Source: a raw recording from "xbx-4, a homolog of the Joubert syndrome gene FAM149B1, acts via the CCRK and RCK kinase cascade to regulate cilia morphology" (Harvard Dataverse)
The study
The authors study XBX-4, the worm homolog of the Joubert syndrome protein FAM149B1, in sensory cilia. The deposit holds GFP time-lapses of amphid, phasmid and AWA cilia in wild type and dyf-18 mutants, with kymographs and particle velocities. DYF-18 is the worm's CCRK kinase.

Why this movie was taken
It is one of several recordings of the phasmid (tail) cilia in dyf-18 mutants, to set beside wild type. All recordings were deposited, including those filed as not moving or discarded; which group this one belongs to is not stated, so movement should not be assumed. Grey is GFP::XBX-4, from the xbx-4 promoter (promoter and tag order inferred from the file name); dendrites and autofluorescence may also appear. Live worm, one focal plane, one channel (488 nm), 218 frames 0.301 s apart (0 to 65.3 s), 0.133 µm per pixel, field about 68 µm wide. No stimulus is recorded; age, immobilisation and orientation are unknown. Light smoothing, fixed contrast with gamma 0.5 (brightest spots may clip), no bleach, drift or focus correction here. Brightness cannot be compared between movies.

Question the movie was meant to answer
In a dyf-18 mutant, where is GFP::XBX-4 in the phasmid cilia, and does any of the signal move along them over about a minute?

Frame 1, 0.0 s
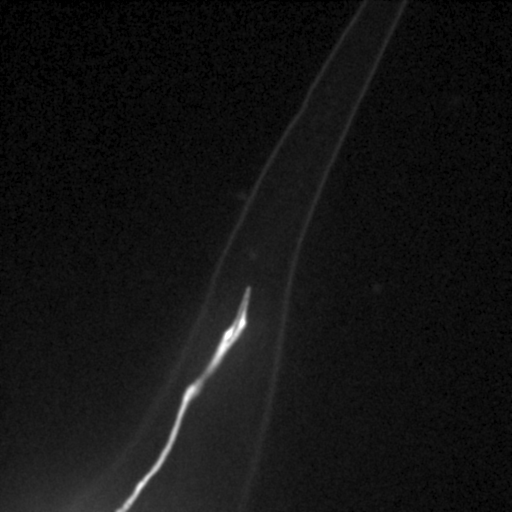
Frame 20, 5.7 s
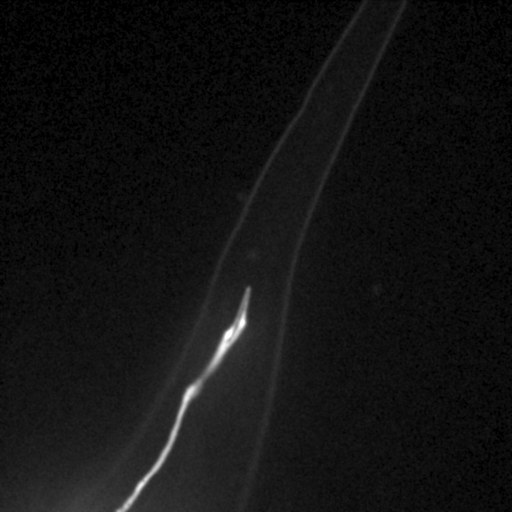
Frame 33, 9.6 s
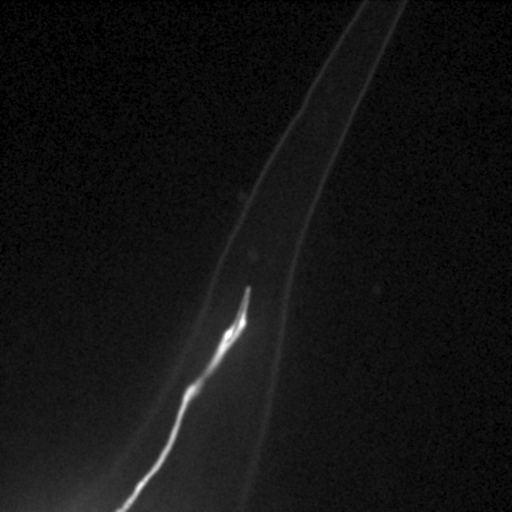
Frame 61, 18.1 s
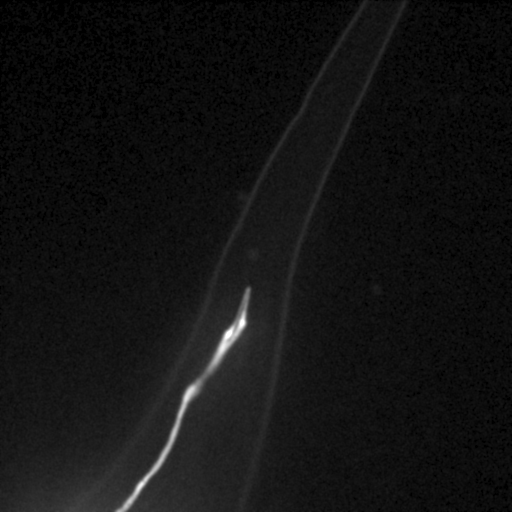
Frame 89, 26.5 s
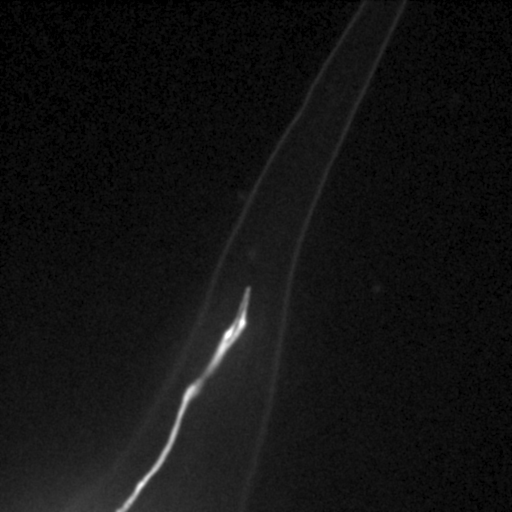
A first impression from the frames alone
A compact XBX-4 packet moves tipward at about 0.15 µm/s, several times slower than wild-type IFT. My notes record a patch 10-15% above the local ciliary signal that moves about 1.6 µm tipward between about 8 and 20 s. The bases, bulge and tip stay put, so tissue drift does not explain it. Known IFT cargo in wild-type phasmid cilia runs at about 0.7-1.2 µm/s (PMC5145144). Without DYF-18, XBX-4 may ride a slowed or poorly coordinated motor assembly, or a motor-linked membrane patch (inference). A stationary cluster that spreads unevenly could mimic the movement. The contact sheets sample too coarsely to confirm the track independently.

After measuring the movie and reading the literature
Cilia protein creeps slowly tipward in kinase mutant
In the tail sensory cilia of worms lacking the kinase DYF-18, patches of the ciliary protein XBX-4 creep towards the cilium tip several times slower than normal ciliary transport; this was clear in two of four mutant movies, weaker in a third, and not found in the fourth or in two normal worms.

What is not established comes first. No motor or IFT marker was imaged, so what carries XBX-4 is unknown. Slow tracks occur in three of four dyf-18 movies, one of them weakly, and in none of two wild types; that is Fisher p = 0.2, so a genotype effect is likely at best.

Phasmid cilia are supplied by intraflagellar transport (IFT), whose normal tipward speed there is about 0.7-1.2 µm/s. The first reader saw a faint XBX-4 patch creeping tipward at about 0.15 µm/s in a worm lacking DYF-18.

The patch is there. It moves 1.6 µm along the right-hand strand in frames 28-64 at 0.14-0.15 µm/s, about 12% above its surroundings. The tissue drifts only about 0.2 px. The track beats shuffled and dendrite controls, narrowly for the hardest shuffle (2.65 against 2.50). The left strand carries a longer track, from near its base at about frame 2 to the outer cilium at frame 61, at 0.20-0.27 µm/s. The reader therefore probably saw the last part of two movements, one in each cilium, where the cilia overlap.

Movie 145 repeats it clearly: several tracks at 0.26-0.44 µm/s over up to 6 µm. Movie 146 has shorter, slower ones that clear the track-search controls, but its direction ratio hardly exceeds the dendrite background (2.3 against 1.9). The fourth mutant, 163, and both wild types give no track, although artificial tracks of 10% excess were recovered in 8-9 of 9 trials. Tracks of 5% were often missed, so fainter slow movement there is not excluded.

The movie is a single plane with no projection, and the controls were processed identically, so averaging or filtering is unlikely to have made a one-way track. Only smoothed 8-bit frames were available.

The best reading is directed tipward transport several times slower than normal. Slowed IFT motors are the natural cause: by their titles, DYF-5 mutation reduces kinesin-2 speed (Burghoorn 2007) and MAK and CCRK regulate kinesin-2 motility (Yi 2018). I know both only from reference lists. A membrane-borne patch, or ill health of particular animals, remains possible.

The nearest paper opened, PMC9391949, places XBX-4, DYF-18 and DYF-5 in one pathway but shows no XBX-4 speed in the passages read. The deposit says it contains kymographs and velocities for dyf-18; the paper itself was not readable. I count this as a new case of a known kind. What may be new is the slow, packet-like movement that differs between animals. Imaging XBX-4 with OSM-3, KAP-1 or an IFT-B protein in more animals, scored blind, would decide it.

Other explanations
1. Ailing or photodamaged worms with slow IFT whatever the genotype (about 25%). FOR: dyf-18 163 lacks slow tracks, so animals differ; only two wild types. AGAINST: neither wild type shows them.
2. Membrane patch or vesicle moved by flow or elongation, not by IFT motors (about 15%). FOR: broad, slow, no visible return. AGAINST: nothing specific; no marker.
3. Stationary cluster spreading unevenly (about 4%). AGAINST: the peak itself travels and keeps about 10% contrast for 3-6 µm in 148 and 145.
4. Drift, focus or registration artefact (about 3% in 148; higher in 145 and 146). FOR: 145 drifts up to about 30 px and 145, 146 and wt_213 have brightness steps. AGAINST: 148 moves at most about 0.2 px.
5. Chance alignment of noise (about 3% in 148 and 145, about 25% in 146). FOR: weak lines occur even in the dendrite. AGAINST: a check controls.
6. Normal IFT aliased by the 0.301 s interval (about 2%). AGAINST: tracks move about 0.3-1 px per frame and are continuous.

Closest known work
Nearest opened: PMC9391949: DYF-18 acts upstream of DYF-5, XBX-4 regulates DYF-18, loss elongates cilia in part through IFT. Same pathway and protein; no XBX-4 movement or speed in the passages read. Its reference list names the two nearest results below.
PMC1855366 (Burghoorn 2007; could not be opened; title only): DYF-5 mutation affects docking and undocking of kinesin-2 motors and reduces their speed in C. elegans cilia. Same pathway and direction; differs in kinase mutated and in watching motors.
Yi, Xie, Ou 2018 Traffic (not opened; title only, search a check did not find it): MAK and CCRK regulate kinesin-2 motility in C. elegans neuronal cilia. Same gene; motors rather than XBX-4.
PMC5145144 (opened): wild-type phasmid anterograde about 0.7 and 1.2 µm/s, measured with RAB-28; the reader's reference value is correct.
PMC3555793 (opened): mammalian MOK knockdown raises IFT speed from about 0.4 to 0.6 µm/s, MRK no effect; opposite direction.
PMC11217292 (opened): DYF-5 loss suppresses hyperactive OSM-3; kinase control of the motor.
PMC13126320 (opened): xbx-4 behaviour.
Left as possibly new: slow, discrete XBX-4 packets in dyf-18 phasmid cilia, varying between animals; the unread paper or deposited velocities may already contain it.

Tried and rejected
Measurements that went against the reading:
- dyf-18 163: no slow track; baseward beats tipward (1.96 against 1.86; 2.13 against 1.66). Its baseward scores are as high as the tipward scores of 146 (2.02, 1.96).
- 146_lo: in the slope spectrum the best baseward value (21.5) exceeds the best tipward (15.9).
- Dendrite: tip/base ratio 1.9 at 0.4 µm/s and slope-spectrum z 38, so these two statistics have a high background.
- 5% test tracks recovered in 3/9 (163_L), 0/9 (163_R), 7/9 (wt_213), 3/9 (wt_210): faint slow movement there is not excluded.
- Only 6 block-shuffle draws per path in a check, 30 in a check.
Methods dropped: single-pixel-shuffle slope spectrum (inflated z); quadratic bleach correction, which failed at brightness steps, replaced by a log high-pass with frame median removed.
Not claimed: fast IFT. Wild-type tip/base ratio peaks near 1.1 µm/s (1.27 and 1.51) but was not tested; 163 peaks near ±0.9 µm/s are not above background.
Ridge fits followed hand-placed guides, so their r values overstate precision; the unguided search is the detection test.
Could the data handling produce it? The movie is one plane, with no projection, and all frames were used. The supplied frames are 8-bit, gamma-coded and smoothed by 0.8 px; raw files were not available. Averaging across the strand can merge the two cilia, and filtering can add shadows beside a track, but neither gives a preferred direction; the baseward, shuffled and dendrite controls had the same processing.

